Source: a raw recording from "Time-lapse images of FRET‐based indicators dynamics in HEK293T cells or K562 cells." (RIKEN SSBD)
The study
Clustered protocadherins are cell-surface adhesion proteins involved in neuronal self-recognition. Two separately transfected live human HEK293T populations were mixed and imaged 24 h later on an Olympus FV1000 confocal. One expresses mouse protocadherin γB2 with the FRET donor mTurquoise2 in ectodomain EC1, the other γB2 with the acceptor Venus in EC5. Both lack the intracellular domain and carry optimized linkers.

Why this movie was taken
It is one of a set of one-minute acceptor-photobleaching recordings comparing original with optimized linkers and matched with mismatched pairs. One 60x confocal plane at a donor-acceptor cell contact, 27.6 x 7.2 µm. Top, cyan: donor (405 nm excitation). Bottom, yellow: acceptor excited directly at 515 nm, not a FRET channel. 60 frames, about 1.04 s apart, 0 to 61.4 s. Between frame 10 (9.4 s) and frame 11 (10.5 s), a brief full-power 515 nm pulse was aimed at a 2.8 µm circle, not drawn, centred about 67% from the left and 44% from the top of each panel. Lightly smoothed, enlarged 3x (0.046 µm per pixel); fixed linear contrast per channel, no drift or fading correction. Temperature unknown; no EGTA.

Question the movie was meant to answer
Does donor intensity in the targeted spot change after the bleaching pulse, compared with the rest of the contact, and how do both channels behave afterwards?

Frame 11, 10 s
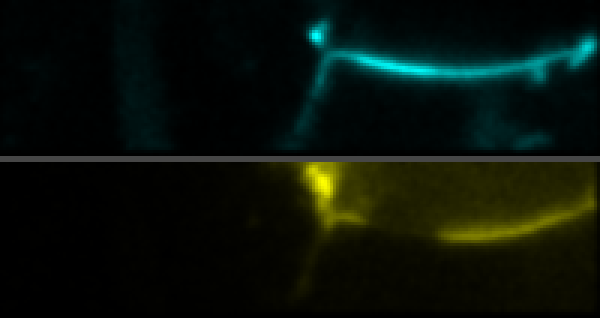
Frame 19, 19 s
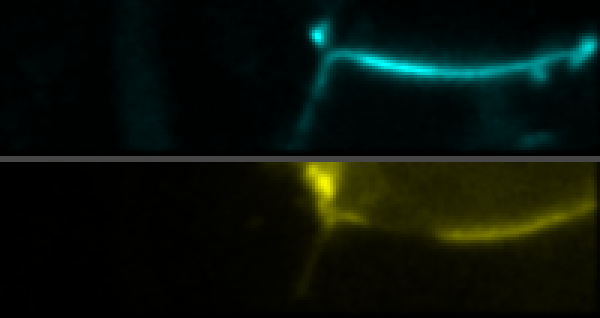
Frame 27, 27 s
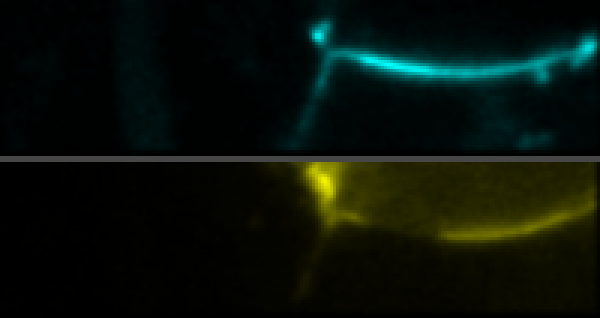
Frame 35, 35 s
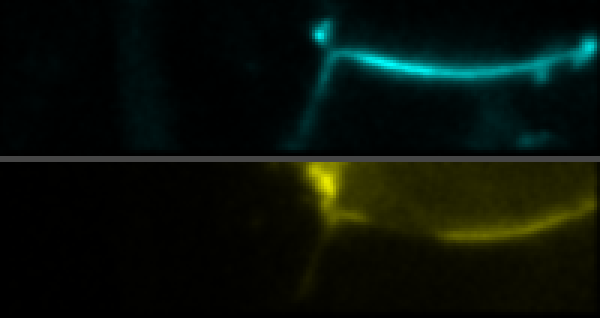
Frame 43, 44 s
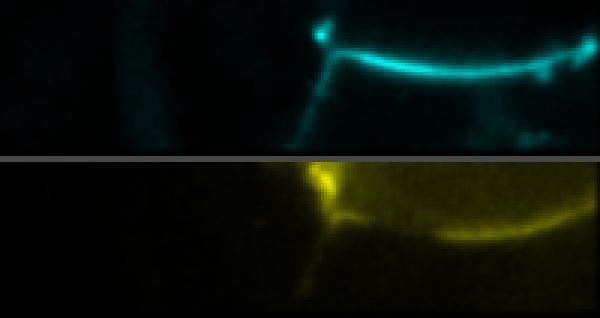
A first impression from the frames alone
Acceptor γB2 without its intracellular domain stays almost fixed for 50 s. The gap does not visibly refill and its edges remain distinct to the end, while diffuse Venus behind it partly recovers within seconds. A freely diffusing membrane protein would have blurred these edges by micrometres. No intracellular domain is present to anchor γB2, so the restraint probably lies in trans binding with cis links, or in crowding. The bleaching light itself could also have crosslinked the molecules. The movie shows slow redistribution over micrometres but not the lifetime of a bond, and it tests only the acceptor side.

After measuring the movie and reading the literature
Tailless protocadherin hardly moves at cell contacts
After fluorescent tags on a cell-adhesion protein were bleached in a small stretch of a contact between two cells, the dark stretch stayed almost unfilled for 50 seconds in six of six movies, although the part of the protein inside the cell had been removed; why it stays put was not tested.

What was not tested comes first: no movie here has unpaired membrane, a mismatched pair, binding mutants, EGTA or a weaker pulse, so the cause of what follows is inference.

Clustered protocadherins bind between cells in trans and are thought to link sideways in cis, building arrays in the contact. The first reader noticed that Venus-tagged γB2, bleached in part of a contact, stayed dark for 50 s even though the protein has no intracellular domain.

The observation is real in 6 of 6 movies (4 with optimized linkers, 2 with original). With haze separated and fading corrected, recovery of the gap centre lies between -2.4% and +3.1%. Ten edges give a mean apparent diffusion of 0.0004 ± 0.0002 µm²/s, none above 0.0016. In the main movie, diffusion of 0.1 µm²/s would have refilled the gap to about half and 0.01 to 0.17, against 0.07 seen.

Some measurements point the other way. The uncorrected gap rises by 0.003-0.015 of its starting value in the first ten seconds in all six movies. Five of ten edges broaden slightly beyond their bootstrap error, while one sharpens, so errors are about as large as these changes. The main right edge creeps inward 0.32 µm, a little more than drift. A minor slow pool is therefore possible. Haze beside the contact recovers clearly only in some places. Donor brightening persists in five movies but not in the sixth.

The data are single confocal planes, all 60 frames used. Smoothing can only blur edges, and exchange from above or below would add recovery, so these could not create the result. Recovery slower than 50 s was not observable.

The likeliest cause is that ectodomains hold one another in a trans-and-cis assembly. The nearest paper, PMC11830823, shows zigzag arrays of tailless γB4 at HEK293 contacts by EM. By contrast, tailless E-cadherin drops to about 30% immobile and LI-cadherin in HEK293 contacts diffuses at 0.124 µm²/s. Crowding remains open. So does crosslinking by the light: acceptor texture away from the pulse is stable in three movies but only weakly in the other three. Only the acceptor is tested, since donors entering the gap would brighten too. Immobility over micrometres says nothing about bond lifetime; the source reports that FRET falls within a second of EGTA in K562 cells.

The source paper (PMC8593154) probably plots the Venus trace (Fig. 2d caption) but, in the passages read, does not discuss mobility. I found no published FRAP of a clustered protocadherin at a contact. What is left as new is a live-cell number for a behaviour that array models already predict.

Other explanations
1. Crowding or steric trapping in a narrow, overexpressed contact, no specific lattice (about 20%). Not excluded. Against: LI-cadherin accumulated in HEK293 contacts diffuses at 0.124 µm²/s (PMC3478510).
2. Photocrosslinking or photodamage by the full-power pulse (about 15%). No power control. Against: edges 1.5-1.9 µm from the centre do not spread; texture away from the pulse persists in main (r 0.84, frames 1-10 vs 51-60), other6 (0.97) and other3 (0.98, only 1 µm long). Mixed: r is only 0.40 in other2, 0.61 in other4, 0.54 in other5, and fixed membrane folds could give the high values. PMC4728362 lowered pulse power for GFP-F and a non-binding E-cadherin and saw no change.
3. Anchoring by endogenous partners or cortex (about 7%). Untested.
4. Imaging artefact (about 3%): fading corrected; drift corrected; single plane, no projection; 0.8-pixel smoothing (0.11 µm) can only blur edges; gap signal lies above zero so black-level clipping does not hide refilling; flow from above or below the plane would add recovery; all 60 frames used. Recovery slower than 50 s is untested.
The donor side is not tested: donors entering the gap would also be unquenched.

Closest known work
Nearest: PMC11830823 (opened, passages): γB4-ΔIC forms ordered zigzag arrays at HEK293 contacts, full-length does not. Same design, predicts immobility; differs in isoform and is static EM, no FRAP in passages returned.
PMC8593154 (opened): same data; Venus time course plotted per caption, mobility not discussed in the passages read.
PMC4728362 (opened, passages): E-cadherin FRAP; deleting the tail lowers the immobile fraction from about 60% to about 30%, the opposite behaviour.
PMC3478510 (opened, passages): LI-cadherin recovers fully in HEK293 contacts within minutes, D = 0.124 µm²/s, about 80 times the largest edge estimate here; it quotes 0.0007 µm²/s for slow E-cadherin, so such slow values are not new for cadherins.
PMC3847041, PMC4660814 (opened, FRAP terms): no match. PMC10544333 (opened): no FRAP passage returned.
PMC5106212, PMC8901172: abstract openings only.
Left as new: a number for exchange of a tailless clustered protocadherin along live contacts. No published FRAP of one was found in five searches, limited to open titles and abstracts.

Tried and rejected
Raw gap intensity over time: rejected, since imaging fades unbleached Venus by about 30-40%. Simple ridge sums: contaminated by recovering haze (main 0.18 -> 0.20), so a line-plus-step fit was used. Joint two-edge fit crashed after main and its widths (0.49-0.59 left) differ from the single-edge fit; it too showed no net broadening. First ridge trace in other2 followed the wrong structure, fixed in a check. Texture away from the pulse: supportive in main, other3, other6, weak in other2, other4, other5. Haze as a fast control: rises in main (one side) and other3 (0.18 -> 0.42), little or not in other2 or on main's other side, so only partial. Donor brightening as a donor mobility test: rejected on logic. An "at least 95% immobile" figure was dropped, as a slow pool would escape the core measure.

